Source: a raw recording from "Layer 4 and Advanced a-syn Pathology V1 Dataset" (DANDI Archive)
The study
Alpha-synuclein preformed fibrils, which seed Lewy-like aggregates, were injected into mouse primary visual cortex (V1), and neuronal calcium was imaged there in vivo: in layer 4 at 3-6 months after injection and, in another mouse line, at an advanced stage. The files do not say whether a given mouse got fibrils or was a control.

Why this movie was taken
It is one of many runs collected to follow V1 activity; nobody chose it for what it shows. Live Scnn1a-Cre:GCaMP8s mouse 1807, 3 months after injection, 480 µm deep. GCaMP8s, targeted mainly to layer 4 excitatory neurons, brightens when they fire; it does not label aggregates. The run is labelled DG, read as drifting gratings; stimulus times are not stored. Left: fluorescence, narrow fixed contrast. Right: same field, dF/F against each pixel's 30th percentile in this clip, 0% (black) to +77% (white); fine speckle is noise, embossed edges are tissue motion. One imaging plane at 10 Hz, 4 raw frames averaged per movie frame (0.4 s); 150 frames, 0 to 59.6 s, excerpted from a 1500-frame run. Frames were rigidly aligned and smoothed; bleaching was not corrected. Scale not recorded; the view may be rotated or mirrored.

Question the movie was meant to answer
Which cells, if any, change in calcium signal during the visual stimulation run, when, and are any changes shared between cells?

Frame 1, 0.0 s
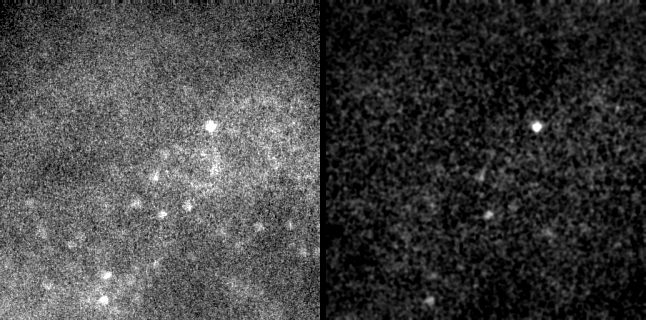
This is layer 4 of mouse V1, the main cortical entry point for visual input from the thalamus. Its excitatory neurons combine thalamic drive with recurrent input from their neighbours and relay it largely toward layer 2/3, while inhibitory neurons, mostly unlabelled here, usually keep their firing sparse. When a labelled neuron spikes, calcium enters through voltage-gated channels and binds GCaMP8s, which brightens quickly and fades as calcium is pumped out, so closely spaced spikes add up. Drifting gratings should engage cells according to their orientation, direction and receptive field. The run asks which cells respond and whether they do so together; fibril-seeded pathology could alter this, but this mouse's treatment is unknown.

At the opening, activity is sparse. One cell is strongly elevated, saturating the dF/F scale, so it probably fired a burst just before or during this frame. A few others, including one in the group below it and one in the pair near the lower edge, are modestly above baseline. Several further compact spots are visible in raw fluorescence but near-silent in dF/F, so their brightness reflects resting calcium or indicator level rather than a current response. The diffuse haze, probably neuropil plus out-of-focus light at this depth, shows no common rise. Without stimulus times, evoked and spontaneous firing cannot be separated.

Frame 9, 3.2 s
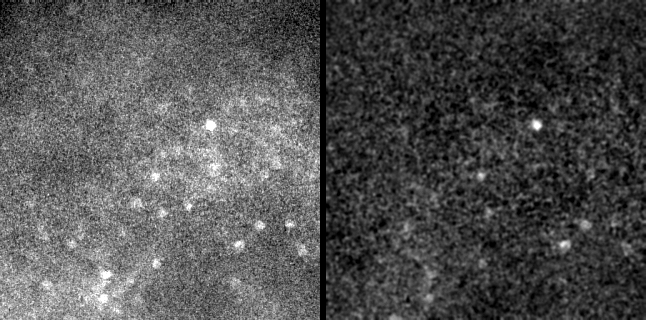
Activity is shifting between individual layer 4 cells rather than rising across the population. Two neighbouring cells to the lower right of the group, near baseline at the start, are now active: one shows a faint rise by about 2.0 s, both are clear by 2.8 s, and the first is brighter now. Shared thalamic drive or recurrent excitation could recruit them close together, but one overlapping episode cannot establish coupling.

Meanwhile, the group cell that was active at the start peaks near 0.4 s and fades over the next few seconds, probably because its firing slowed and calcium was cleared. The strongly active cell stays bright throughout. GCaMP8s usually decays in well under a second after brief firing, so this cell probably kept spiking; abnormally slow calcium clearance is a less likely alternative. The haze dips around 2.0 s and then recovers, which could be neuropil activity or slight axial motion.

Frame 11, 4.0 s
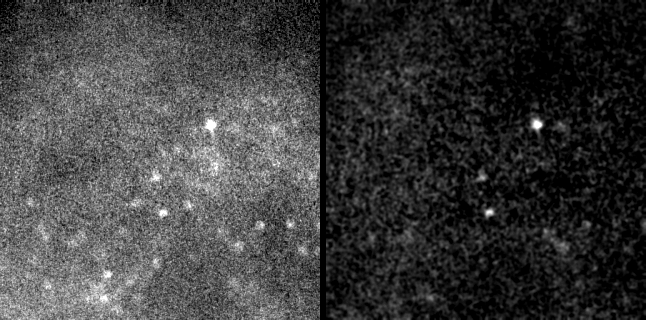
Activity passes from one small set of layer 4 cells to another. A cell in the group below the persistently active neuron, barely above baseline at 3.2 s, brightens sharply by 3.6 s and stays high at 4.0 s. A rise within one 0.4 s frame fits a short run of spikes with fast calcium entry. The active pair to the lower right fades as this happens: one cell has already weakened by 3.6 s and the other drops mainly by 4.0 s, so they probably slowed or stopped firing at slightly different times. Differently tuned cells could hand over this way as a grating changes, but spontaneous firing would look the same.

The haze dips again at 4.0 s, as it did near 2.0 s. Slight axial motion or lower neuropil activity could exaggerate the pair's late drop, but a field-wide dip cannot explain the group cell's rise. The persistent neuron remains saturated, so changes in its firing may be hidden.

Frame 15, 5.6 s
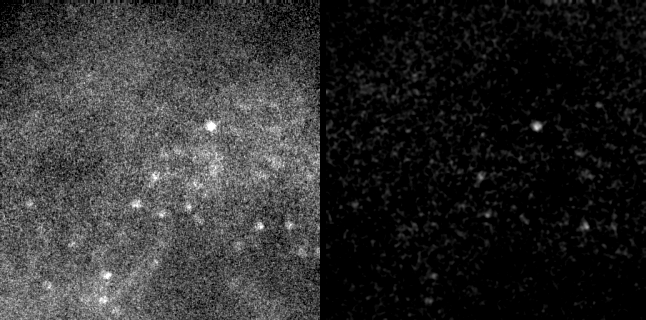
The latest bout of layer 4 firing ends quickly, and no comparably strong response replaces it. The group cell that was bright at 4.0 s falls from about 60% to 33% dF/F by 4.4 s and to 19% by 5.2 s, as expected if spiking stops and calcium is pumped out. This fast first drop shows that GCaMP8s can track short bouts here, and fits the idea that the persistent neuron above it has been spiking repeatedly.

That neuron now comes off saturation, weakening through 4.8 and 5.2 s but staying well above baseline at 5.6 s. Its firing has probably slowed rather than stopped, perhaps through weaker drive or adaptation. The haze also falls and is lowest at 5.6 s, so lower neuropil activity or slight axial motion could add to the decline.

The lower-right pair comes apart. The member that had weakened first shows two small rises, at 4.4 and 5.6 s, each about a third above baseline, while its partner stays quiet. The two cells shared one bout near 3 s, but whatever drove it does not bind their later firing. Nothing suggests a shared population response.

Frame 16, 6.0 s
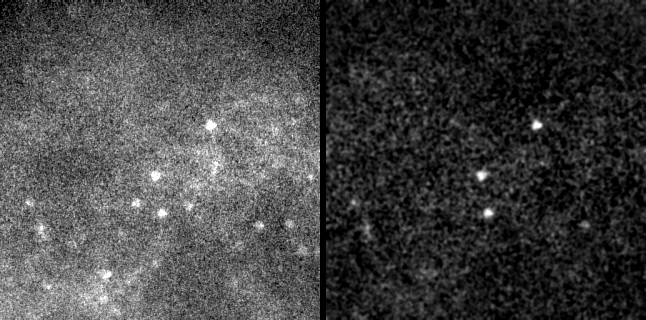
Two layer 4 cells in the group below the persistent neuron become strongly active together, the clearest shared rise so far. Both were only faintly above baseline at 5.6 s and are near the top of the dF/F range at 6.0 s, so each probably fired a short run of spikes within this interval. The persistent neuron also strengthens again, which supports slowed rather than ended firing. Common thalamic drive to similarly tuned cells, recurrent excitation or chance overlap could all align them; 0.4 s sampling cannot order their spikes, and one episode cannot show coupling.

The haze recovers across the field, but it is far weaker than these somatic rises, and other visible cells in the group and near the lower edge stay quiet. Recruitment is therefore selective. Toward the left edge, a faint elongated structure appears, perhaps a weakly active cell or process; a slight focal shift could also reveal it and may exaggerate the other changes.

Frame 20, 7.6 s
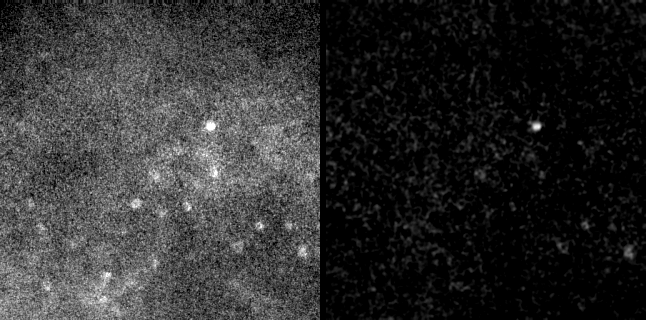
The jointly recruited pair in the group below the persistent neuron winds down over about a second. Both cells are still strong at 6.4 s, weaken by 6.8 s and are near baseline at 7.6 s, though the lower one starts higher and fades more by 7.2 s. The lower cell's first step down is gentler than after 4.0 s, so its firing may have tapered briefly, but both bouts take about a second to clear. A shared onset with differing declines fits common drive to cells that adapt or are tuned differently, but still does not show coupling.

The persistent neuron stays very bright and dims only slightly at 7.6 s, so it is probably still firing. To the lower right, one cell rises weakly around 6.8 s, and another near the edge of the field is modestly raised by 7.2–7.6 s, at most a weak response.

The haze drops sharply at 7.6 s while cells on opposite sides fade and sharpen, which suggests focal motion and probably exaggerates the pair's final loss. The elongated structure on the left has also faded, so its origin remains uncertain.

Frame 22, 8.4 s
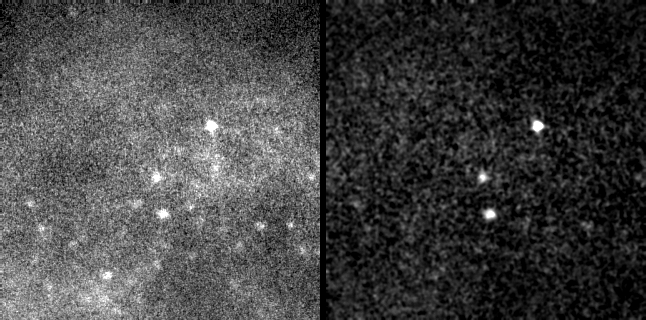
Two layer 4 cells in the group below the persistent neuron rise together, probably the same pair that was recruited at 6.0 s. Both are near baseline at 7.6 s, clearly raised by 8.0 s and brighter still at 8.4 s, when the lower cell is the stronger. Calcium that builds over two frames suggests spiking that continued or accelerated, rather than one brief burst. If it is the same pair, a second joint rise about two seconds after the first makes chance overlap less likely. Shared thalamic drive or local excitation becomes more plausible, though neither is shown.

The persistent neuron returns to saturation at 8.0 s, so its dip at 7.6 s was brief and probably partly focal. The cell near the right edge fades over the same interval. Because nearby cells also dim in raw fluorescence and the haze recovers, a focal shift probably contributes to these opposite changes, but the pair's large, selective rise still favours real firing.

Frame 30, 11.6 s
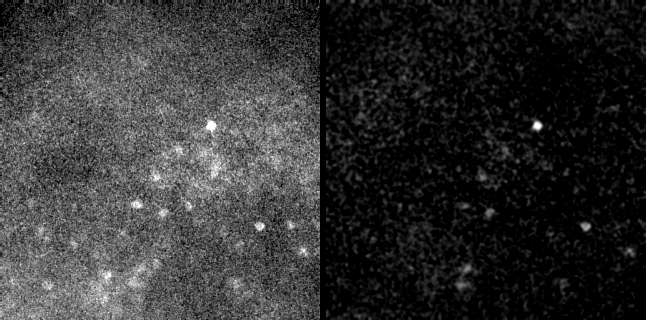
The joint bout in the group below the persistent neuron winds down, and activity moves toward a lower-right cell. Both members of the pair are still strong at 8.8 s but weaker by 9.6–10.0 s, so their firing probably slowed and calcium was cleared. At 10.4 s they rise again, more modestly. The lower-right cell, nearly quiet at 10.0 s, more than doubles its dF/F at the same time, stays high at 11.2 s and begins to fade by 11.6 s, which fits a short run of spikes.

Recruitment is wider than this local set. A small spot far above the group, silent before 9.2 s, builds to a peak at 10.4 s and is gone by 11.6 s, and a third group cell also rises at 10.4 s. The haze lifts too, so neuropil activity or focal motion may add to the weaker increases, but the lower-right cell's is too large and local for that alone. The pair has now risen near 6.0, 8.0 and 10.4 s, which strengthens the case for shared input, perhaps paced by the grating, though that is untestable without stimulus times.

The persistent neuron remains bright throughout. Two spots near the lower edge rise faintly at 11.6 s against falling haze, and are not yet clear responses.

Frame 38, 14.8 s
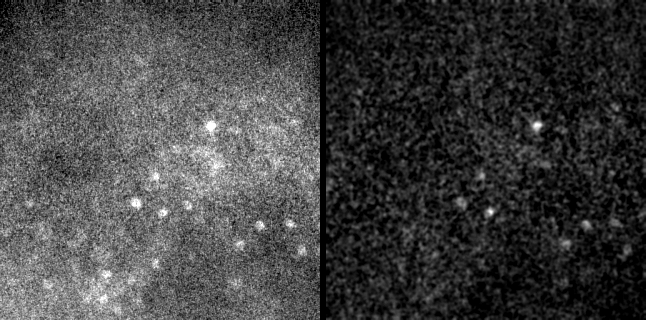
Two layer 4 cells in the group below the persistent neuron, probably the earlier pair, become active together again after a lull. Both are weak at 12.0–12.8 s and rise by 13.2 s, then peak one frame apart, the lower cell at 13.6 s and the upper at 14.0 s, before easing by 14.4 s. Each probably fired a modest bout. At 14.8 s the lower cell brightens again while the upper one does not, so any shared drive does not dictate all their firing; tuning, adaptation or local inhibition could separate them.

The haze complicates this: it is lowest at 12.4–12.8 s, partly recovers at 13.2 s and climbs across the field at 14.8 s. Several of the pair's joint rises have coincided with such recoveries, so focal motion or neuropil activity may inflate their apparent synchrony. This bout is harder to dismiss, because haze stays low to 14.4 s and the upper cell peaks while the persistent neuron dims. The small late rises in a third group cell and several lower-right cells remain ambiguous.

The persistent neuron dims at 12.0–12.8 s, recovers, dips again at 14.0 s and strengthens, never reaching baseline. The two spots near the lower edge fade by 12.8 s without becoming clear responses.

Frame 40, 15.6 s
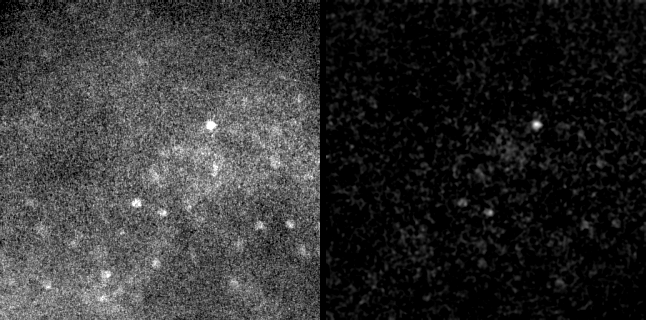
The layer 4 group below the persistent neuron winds down, and its cells do not all fade alike. The group's lowest cell, the strongest at 14.8 s, stays high at 15.2 s and weakens by 15.6 s but remains above baseline, so it probably kept spiking briefly before slowing. Two group neighbours are weaker through 15.2 s; by 15.6 s one is only slightly raised and the other is nearly lost.

The lower-right cells fade earlier, mostly by 15.2 s, while a few cells nearer the lower edge rise faintly at 15.2 s and then fade. These small opposite changes could be brief firing, but the haze drops throughout and several cells also blur in raw fluorescence, so a focal shift is at least as likely. It probably exaggerates the shared decline too.

The persistent neuron strengthens at 15.2 s and stays bright despite that drop, which supports continued firing. A diffuse patch just below it remains slightly raised, perhaps local neuropil activity or out-of-focus cells.

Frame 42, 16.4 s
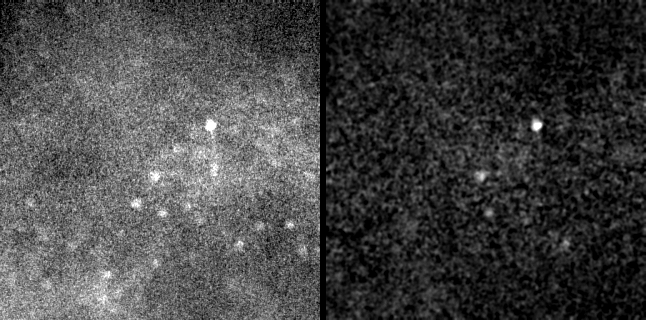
A cell in the upper part of the group becomes clearly active while the persistent neuron returns to saturation. The group cell is near baseline at 15.6 and 16.0 s, then rises sharply by 16.4 s, in raw fluorescence as well as dF/F, which fits a short run of spikes. The group's lowest cell fades at 16.0 s and recovers only modestly, while its neighbour to the left loses its weak signal by 16.4 s, so the group is not recruited as a unit. A lower-right cell also rises, but more weakly.

The persistent neuron drops steeply at 16.0 s, though not to baseline, before rebounding. A brief pause in firing could do this, but the group's left cell holds up or brightens at 16.0 s as the lowest cell dims, so a focal shift probably contributes. Haze rises across the field at 16.4 s, which makes the smaller increases ambiguous; the upper group cell's rise is too local and strong for haze alone.

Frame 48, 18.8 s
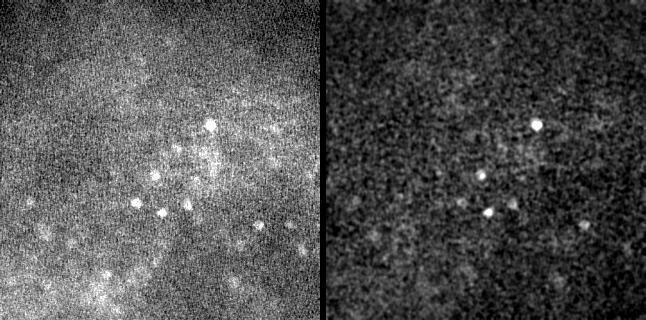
The upper and lowest cells of the layer 4 group, probably the recurring pair, hold their longest joint bout so far. Both are bright by 16.8 s, dim somewhat at 17.6 s and strengthen again at 18.4 s; the lowest cell stays near the top of the range at 18.8 s while the upper one eases. GCaMP8s fell much faster here after earlier bouts, so both cells probably kept spiking throughout. They stay clearly raised while the haze is lowest at 17.6–18.0 s, so haze cannot explain their shared activity, which restores some weight to common thalamic or recurrent drive. Their dip and rebound do follow the haze, so focal motion may contribute.

Recruitment then widens. The group's right cell becomes clear at 18.4 s with a weaker neighbour, the left cell is faintly raised, and a lower-right cell brightens at 18.8 s as those neighbours fade. The weaker rises remain ambiguous because the haze climbs too. The persistent neuron stays bright.

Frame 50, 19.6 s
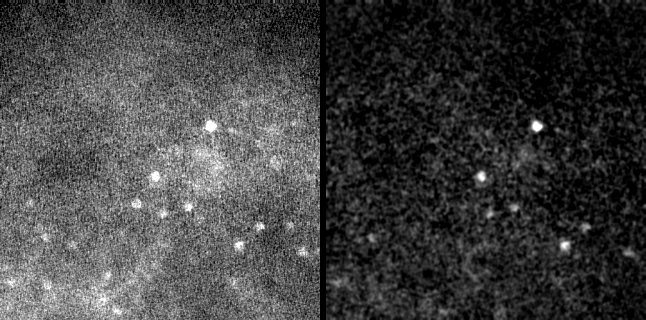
The recurring layer 4 pair separates, and activity passes between the two lower-right cells. The group's upper cell holds at 19.2 s and strengthens by 19.6 s despite falling haze, so it probably kept firing. The lowest cell, stronger at 18.8 s, weakens in steps to a faint signal. If the two share drive, that drive does not fix how long each fires; different tuning, adaptation or inhibition could separate them.

The lower-right cells are the same two that fired together near 3 s. One stays active at 19.2 s and then fades; its partner, only weakly raised since that early bout, brightens sharply at 19.6 s, as a short run of spikes would. They now fire in succession, so their early overlap did not mark a fixed partnership. Focus complicates this handover: in raw fluorescence the brightening cell and a far-left cell change from blurred patches to compact spots, while a cell near the lower edge disappears. Axial motion therefore probably enlarges the rise and may dim the lowest cell, although the lower-right cell gains far more than the far-left cell, which favours real firing.

The persistent neuron stays saturated.

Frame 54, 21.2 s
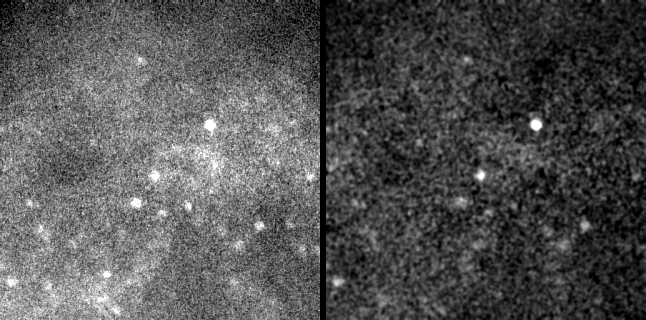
The recurring pair stays separated. The group's upper cell remains bright throughout, while the lowest cell stays faint. The upper cell has now been clearly raised for about 5 s, well beyond the fast decays seen earlier, so it has probably kept spiking without its partner. Any input they share is therefore not enough to keep both firing.

The lower-right cell that brightened at 19.6 s peaks at 20.0 s, holds at 20.4 s despite lower haze, then weakens at 20.8 s and is faint by 21.2 s. This fits a bout of about a second followed by calcium clearance, and strengthens the case that its rise was real firing. The cell also blurs at the end, so a focal shift probably steepens the loss.

A new cell joins at the far lower left. Faint and unsteady until 20.4 s, it is clear at 20.8 s and strong by 21.2 s, well above the local haze. The group's left cell also rises modestly from 20.8 s, before the main haze increase, perhaps through weak firing. By 21.2 s haze lifts across the field, and weaker spots emerge far above the group and near the right edge, which could be firing or focus. The persistent neuron stays saturated.

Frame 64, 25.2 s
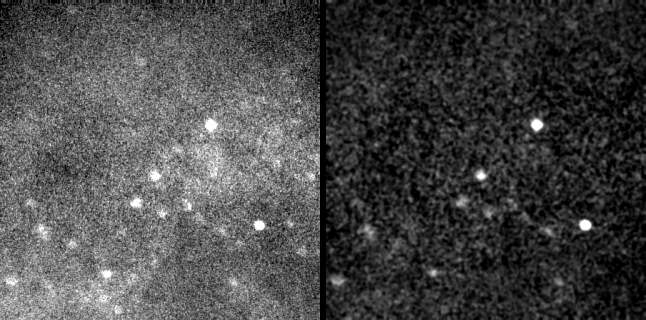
Layer 4 reaches its broadest recruitment so far, as several scattered cells become strongly active together. A lower-right cell is modestly raised at 21.2 s, brighter at 22.0 s, saturated by 22.4 s and still saturated at 25.2 s. Calcium held this high for about 3 s probably reflects repeated spiking, since earlier bouts here decayed within about a second. The far lower-left cell stays high too, near the top of the range at 23.2–24.8 s, and two others on the left are strong between 22.0 and 24.8 s. All weaken by 25.2 s. A preferred grating or a rise in arousal could drive such firing across the field, as could spontaneous activity.

The haze peaks at 21.6–22.0 s, its highest level in the clip so far, and roughly halves by 25.2 s. It can inflate the onset of these responses but not their maintenance, because they outlast its fall.

The group's upper cell stays active, easing at 22.4–23.2 s and rebounding by 24.0 s. Its left neighbour does roughly the reverse, peaking at 22.4 s, weak by 24.0 s and modestly raised at 25.2 s, so the group is still not acting as a unit. Motion around 24.0 s and changing focus could contribute to these opposing changes. The persistent neuron remains saturated.

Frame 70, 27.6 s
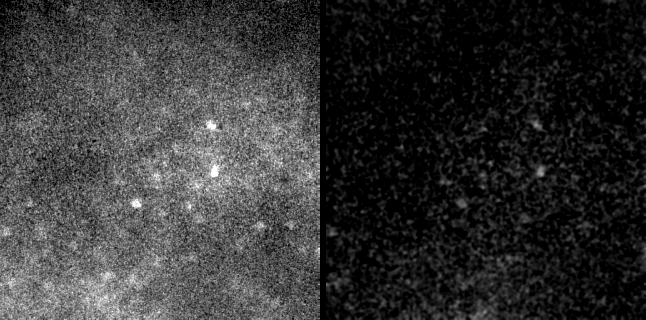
The signals that had persisted in layer 4 collapse across several cells, but the tissue also moves through the imaging plane, so falling spiking is not the only cause. Between 25.6 and about 26.8 s the fine texture between the active cells changes across the field, which a change in firing of a few somata would not produce. In step with it, the group's upper cell becomes weak by 26.0 s, the far-left cells blur, and a cell sharpens out of the diffuse patch just below the persistent neuron, peaking in dF/F around 26.4–26.8 s and still visible at 27.6 s. That patch was therefore probably at least partly an out-of-focus cell. These changes most likely mix firing with cells leaving and entering focus.

The persistent neuron and the lower-right cell fade over a longer time. The first stays bright to 26.0 s, then weakens to only slightly above the haze at 27.6 s, its lowest level yet; the second leaves saturation by 26.0 s and is lost by 27.6 s. Two seconds is slow for GCaMP8s after an abrupt stop, so firing could have tapered, through adaptation or a grating change, while the plane moved away. The haze also drops at 27.6 s, so this shared decline is weak evidence for coordinated silencing.

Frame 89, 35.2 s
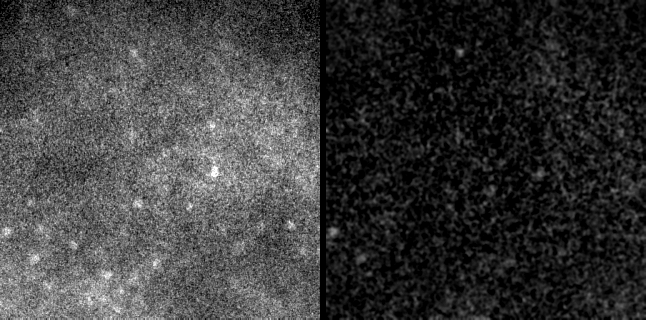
The visible layer 4 cells enter a prolonged quiet phase, but they are no longer the same optical sample. The plane does not return: after 27.6 s the fine tissue texture moves a little further and settles by about 30 s. The recurring pair and the far-left cell lose their compact resting images, falling below the level they showed between bouts, so their silence cannot be read as stopped firing. The persistent neuron and the lower-right cell are still visible as dimmer spots and show no strong response, so a real fall in their spiking is plausible, though displaced focus could also dim them.

Two cells that remain in view make small, brief rises. The group's left cell, which kept its resting image, is modestly raised at 29.6–30.4 s and lost by 31.2 s; the central cell below the persistent neuron is raised at 30.8–31.2 s and again from 34.8 s. Layer 4 is therefore quiet here rather than silent. Weaker visual drive, adaptation or lower arousal could contribute.

Haze bottoms near 28.4–28.8 s and recovers by 31.2–32.8 s without bringing the strong responses back, which does not separate lost firing from lost focus. A small spot far above the group appears near 31 s and again at 35.2 s, now with weak left-edge and lower-left signals; refocusing is at least as likely as firing.

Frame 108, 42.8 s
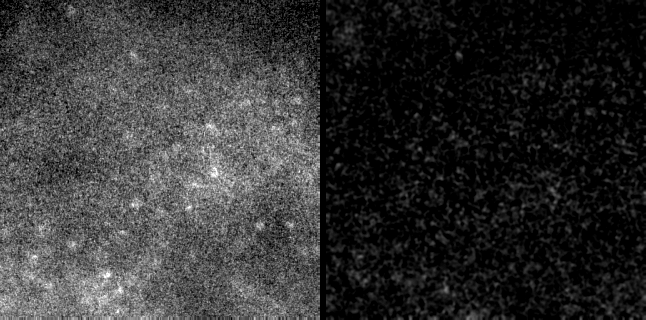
The lull gives way to brief bouts in several widely separated layer 4 cells, and the population then falls quiet again. A lower-left cell, modestly raised since about 37 s, peaks at 39.6 s. The central cell, already the brightest in raw fluorescence, is modestly raised from 39.2 s and strongest at 40.0–40.4 s, when a cell near the lower edge also peaks. A cell toward the right edge is raised from 39.6 s, is highest at 41.2 s and fades by 42.8 s. The first three lose most of their signal within about a second, so each probably fired a short run of spikes; the right-edge cell probably fired for longer. Haze is low from 39.6 s, so a general neuropil rise cannot explain them. Partly overlapping, staggered activity could come from shared visual drive reaching differently tuned cells, or from chance.

Focus remains a rival explanation for part of this. The lower-edge cell appears where little was visible before, and the central cell is dimmer and blurred by 42.8 s. Haze lifts across the field at 37.6 s without strong somatic responses, again separating diffuse signal from cell firing. The sustained activity of the first 26 s has not returned, but some of the cells that carried it are no longer in focus.

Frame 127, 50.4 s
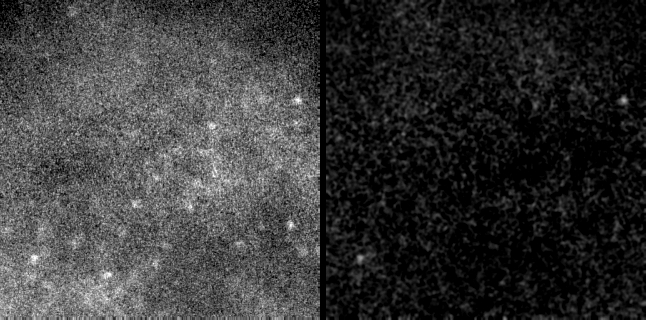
Layer 4 activity returns, but in scattered single cells rather than the earlier group. A cell near the right edge, nearly quiet at 42.8 s, rises from 43.2 s, is strong at 44.0 s and stays so for over 2 s, peaking at 46.0 s before it is lost by 47.6 s. It is moderately raised again at 49.6–50.4 s. Given how fast GCaMP8s decays here, the long plateau suggests repeated spiking, followed by a pause and a second bout. A lower-edge cell is weakly raised around 43.2–44.0 s and again near 45.6–46.8 s, but fades at 44.4 s while the right-edge cell holds, so any shared drive was loose.

At 48.0 s another cell, lower along the right edge, is active alone while haze is at its lowest, which argues for local firing. It starts at 47.6 s, as the right-edge cell is lost, and fades over about two seconds. The lower-left cell's modest signal at 50.4 s is less certain.

Focus still shifts: the central cell blurs at 46.4 and 50.4 s, when the right-edge cell is compact. Both are sharp at 44.0 s, however, so focus cannot explain everything. Haze rises at 49.2 s, mostly without strong somatic responses.

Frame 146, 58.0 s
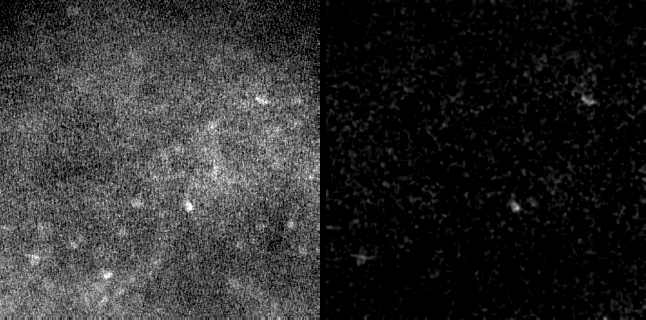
Layer 4 stays in its sparse mode, with scattered cells taking brief turns. The right-edge cell is back to baseline by 51.6 s, so its repeated bouts have ended or paused. The lower-left cell, which I called uncertain at 50.4 s, now looks more convincing: still raised at 51.2 s, faint at 51.6–52.8 s, modest at 54.4 s and raised again at 55.6 s, when haze is low, it probably fired intermittently rather than in one burst.

At 56.0 s the cell lower along the right edge fires alone, as it did at 48.0 s. It rises within one frame against almost no haze and fades over the next second, one of the clearest single-cell responses of this half.

Two other cells then overlap. The right cell of the early group, just below the central cell, and one toward the upper right are both slightly raised at 56.8 s; the upper-right cell peaks at 57.6 s and the group cell at 58.0 s. Haze is weak, so this looks cell-specific, but one overlap with offset peaks does not show shared drive. The upper-right and lower-left cells are stretched sideways at 58.0 s, so tissue motion distorts their signals.

Haze peaks at 54.4 s without strong somatic responses, and the early sustained firing has not returned.

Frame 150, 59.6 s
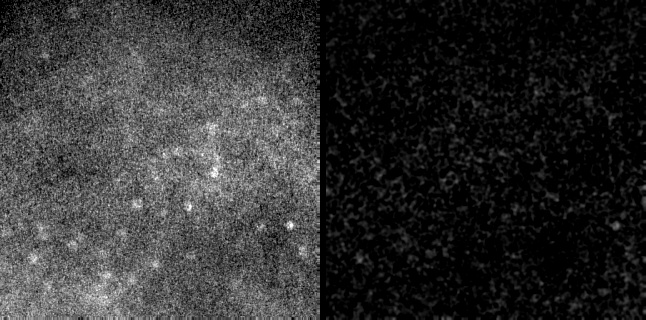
The last paired rise ends quickly, leaving the visible layer 4 cells almost silent as the clip closes. The upper-right cell is nearly lost by 58.4 s, while the group cell below the central one weakens but persists until its signal goes by 58.8 s. Brief firing followed by fast calcium clearance fits both, and the staggered declines give no added support for shared drive. Haze lifts slightly at 58.8 s as they vanish, so a general dimming cannot explain the loss. The central cell sharpens by 59.2 s with only a modest dF/F rise, so refocusing may contribute. The lower-left cell stays weakly raised to 59.2 s, and a cell toward the right edge is sharp and faintly raised at 59.6 s; neither is a clear new response.

Across the minute, sustained signals in a few cells gave way to sparse, brief bouts, but the change coincides with a lasting shift of the imaging plane at about 26 s, so the two halves partly sample different cells. The recurring pair remains a candidate for shared activity within the first 20 s. Focal shifts and missing stimulus times leave grating drive and coupling unproven, and nothing here speaks to fibril pathology.

